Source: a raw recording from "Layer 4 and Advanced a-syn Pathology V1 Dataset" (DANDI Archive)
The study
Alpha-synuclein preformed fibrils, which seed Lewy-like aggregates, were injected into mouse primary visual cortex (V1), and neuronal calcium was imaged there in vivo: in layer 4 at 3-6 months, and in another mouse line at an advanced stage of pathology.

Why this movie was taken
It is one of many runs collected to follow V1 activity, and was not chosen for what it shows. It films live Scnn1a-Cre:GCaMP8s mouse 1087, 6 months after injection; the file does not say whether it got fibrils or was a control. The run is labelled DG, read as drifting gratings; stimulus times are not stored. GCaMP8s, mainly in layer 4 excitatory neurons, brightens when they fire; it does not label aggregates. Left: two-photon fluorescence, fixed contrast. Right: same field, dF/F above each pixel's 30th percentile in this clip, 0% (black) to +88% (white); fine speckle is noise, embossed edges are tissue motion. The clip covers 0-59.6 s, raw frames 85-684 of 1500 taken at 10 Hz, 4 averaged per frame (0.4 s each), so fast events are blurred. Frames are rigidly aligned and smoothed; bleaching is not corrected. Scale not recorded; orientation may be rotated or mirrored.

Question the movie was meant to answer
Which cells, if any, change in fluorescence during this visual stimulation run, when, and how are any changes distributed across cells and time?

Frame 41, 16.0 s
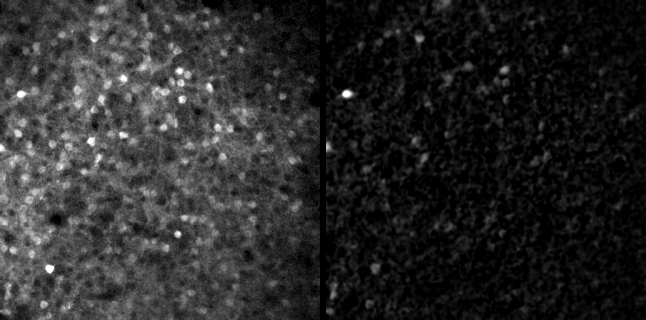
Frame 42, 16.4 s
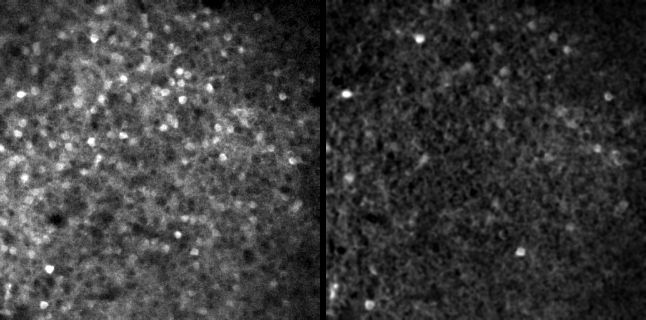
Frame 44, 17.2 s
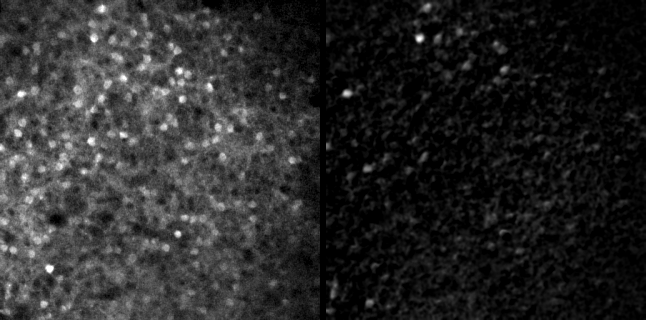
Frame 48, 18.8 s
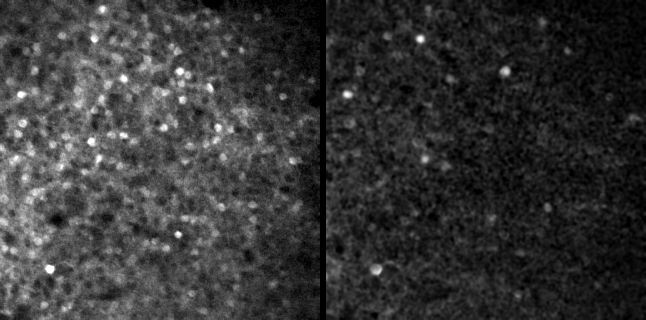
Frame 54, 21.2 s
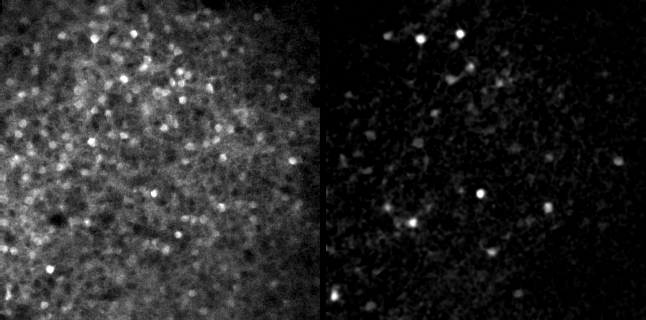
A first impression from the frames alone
The same scattered set of layer 4 neurons returns in three separate episodes. The notes describe these cells under different names, but matching positions across the sheets shows the same four bodies raised together, some weakly, at about 16.0-17.2 s, again at 22.0-23.6 s, and again at 50.8-51.6 s. The 'elongated cell left of mid-field' at 50.8 s is the lower mid-left neuron of 18.4 and 22.0 s. A fifth cell, the upper mid-left neuron, joins the first two episodes strongly or modestly but is not prominent at 50.8 s. The cells are not all adjacent, so local glow or displacement does not easily link them. The strong episodes at 22 and 50.8 s lie about 29 s apart, not a whole number of 4 s cycles, so the set may reflect recurrent or state-driven co-activation rather than one stimulus phase. Recurring ensembles are known in mouse V1; that this is one is inference, since the cells were picked after the fact and they are among the more active cells here.

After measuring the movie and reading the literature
Four scattered visual cortex neurons repeatedly brighten together
In one minute of mouse visual cortex activity, four widely spaced neurons brightened close together in several bursts more than independent timing predicts, but all four were up at once in only two bursts, the firm core is three cells, and whether a shared visual stimulus or an internal pattern drives them is untested.

What could not be tested comes first: the cause. Stimulus times, behaviour, treatment and the other 900 raw frames are absent, so an intrinsic ensemble cannot be separated from a shared stimulus.

What is seen is narrower than reported. The four named neurons are real, discrete somata up to about 125 pixels apart. All four are up together in two bursts, not three: 22.0-23.2 s and a single frame at 50.8 s. At least three are up in four bursts, making about two epochs. The claimed 16-17.2 s episode falls between two partial bursts, A-B-C at 15.2 s and A-C-D at 18 s; at 50.8 s A only blips and C peaks 1.2 s late. The fifth cell behaves as described.

The co-activation itself exceeds chance. Mean pairwise correlation is 0.67, above all 20,000 circular shifts. When the best quartet is sought exhaustively in shifted data, 1 of 200 copies reaches it. It survives regression on motion, sharpness and field mean (0.66), and the surrounding rings correlate at only 0.13, although sharpness dips mildly at 21-23 s. Averaging four raw frames hides fine order but cannot create bursts of one to four seconds.

Several measurements cut against a special ensemble. Fifty-seven quartets sharing none of these cells score as high. Thirty-three quartets meet a stricter three-burst rule that this set fails. The wider pattern at 22 s does not significantly return (0.31 at 52 s, null 95% 0.386). Coupling is loose: moving traces by up to 0.8 s barely lowers it (0.56). On the other side, of 1383 quartets coupled in the first half only 8 remain above 0.5 in the second, this one among them, but the examples listed swap members around B, C and D, and one with another cell does better (0.73). B, C and D are the firm part; A is loose.

The set cannot be followed, since none of five other movies shows this field. More generally, pair coupling carries over weakly between half-minutes here and in four of five others, yet most tight pairs loosen: 6 of 40 persist here, and in the other gratings run of this mouse 8 of 52, no better than base rate.

Shared tuning or feedforward drive is my best guess (0.55, inference); state, intrinsic recurrence and after-the-fact choice remain. The first reader's 4 s argument fails, as no such rhythm is detectable.

The record reports none of this and no source paper was found. The nearest opened paper, PMC8376248, establishes recurring ensembles in layer 2/3 of mouse visual cortex; only the layer 4 setting is left as new. No disease conclusion is possible.

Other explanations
1. State-driven co-activation (running, arousal). For: irregular timing. Against: median change across cells in the bursts is only -0.012 to +0.012, and r is unchanged after removing the field mean. 0.17; untestable without behaviour.

2. Intrinsic recurrent ensemble (first reader). For: known in V1 layer 2/3 (PMC8376248); of 1383 quartets with first-half r>=0.6, only 8 exceed 0.5 in the second half, and ABCD is one (0.59). Against: the listed examples among those 8 swap members freely (B, C, D with cell (17,256) scores higher, 0.73); A is one frame at 50.8 s, E drops out, C lags; the wider pattern fails to return. Circular shifts cannot separate this from a common stimulus. The '29 s is not a multiple of 4 s' argument fails because no 4 s rhythm is detected and grating order may be shuffled. 0.13.

3. After-the-fact choice among 107 active cells, with few events. For: 57 unrelated quartets score as high; only about two epochs; the reader had seen all episodes, so the second half is not a true hold-out. Against: 1 of 200 exhaustively searched shifted datasets reaches ABCD. 0.12.

4. Motion, focus, neuropil or display. Against: 0-1 cells darken below -0.2 in the bursts; the flagged motion frames are 0.0 and 4.4 s; regression leaves r at 0.663. For: the mild sharpness dip at 21-23 s. 0.03.

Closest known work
Nearest opened: PMC8376248 (passages), Long-term stability of cortical ensembles. Same: two-photon imaging of mouse visual cortex, recurring coactive groups in spontaneous and drifting-grating sessions; >60% of neurons in spontaneous ensembles later tuned to a stimulus. Differs: layer 2/3, long recordings, known stimuli. What is left as new here is only the setting: a layer 4 line in a fibril study, one set in one 60 s clip.

PMC8643497 (passages): striatal fibrils, layer 2/3 of somatosensory cortex; pairwise correlation raised during whisking, not in stationary epochs, tested against circular shuffles. Differs: area, layer, injection site, no recurring set.

PMC6971207 (passages): Scnn1a-Cre layer 4 V1 cells with gratings; concerns familiarity plasticity, and the passages read did not treat ensembles.

Abstracts only: PMC11015011, V1 ensembles with activated and inactivated cells; PMC10346858, V1 ensembles after associative learning.

PMC4191792, tried from memory, is not in the collection and is not used.

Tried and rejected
- A check failed and a check gave no output; redone in a check.
- A check's named-cell and 'excluding named' rows are invalid (cell order had been overwritten); redone in a check. Its pair statistics without names are superseded by a check, which adds motion, sharpness and field-mean removal.
- My first draft said many of the rival quartets share cells with A-D. Wrong: 57 of 59 share none.
- The greedy best-quartet null (max 0.663) is replaced by an exhaustive one: 1 of 200 reaches the data.
- Whole-pattern return: not significant. Periodicity: none in the main movie (one of six movies, 16239153, gives p 0.03 uncorrected at 13.95 s). Same field elsewhere: none.
- Excerpting and averaging: the clip is 600 of 1500 raw frames, 4 averaged per frame (0.4 s). Averaging hides order below 0.4 s and can make near-simultaneous events look joint, but it cannot create bursts lasting 1-4 s in separate somata. The excerpt limits evidence to about two epochs, and the 30th-percentile baseline is clip-specific. There is no depth projection.

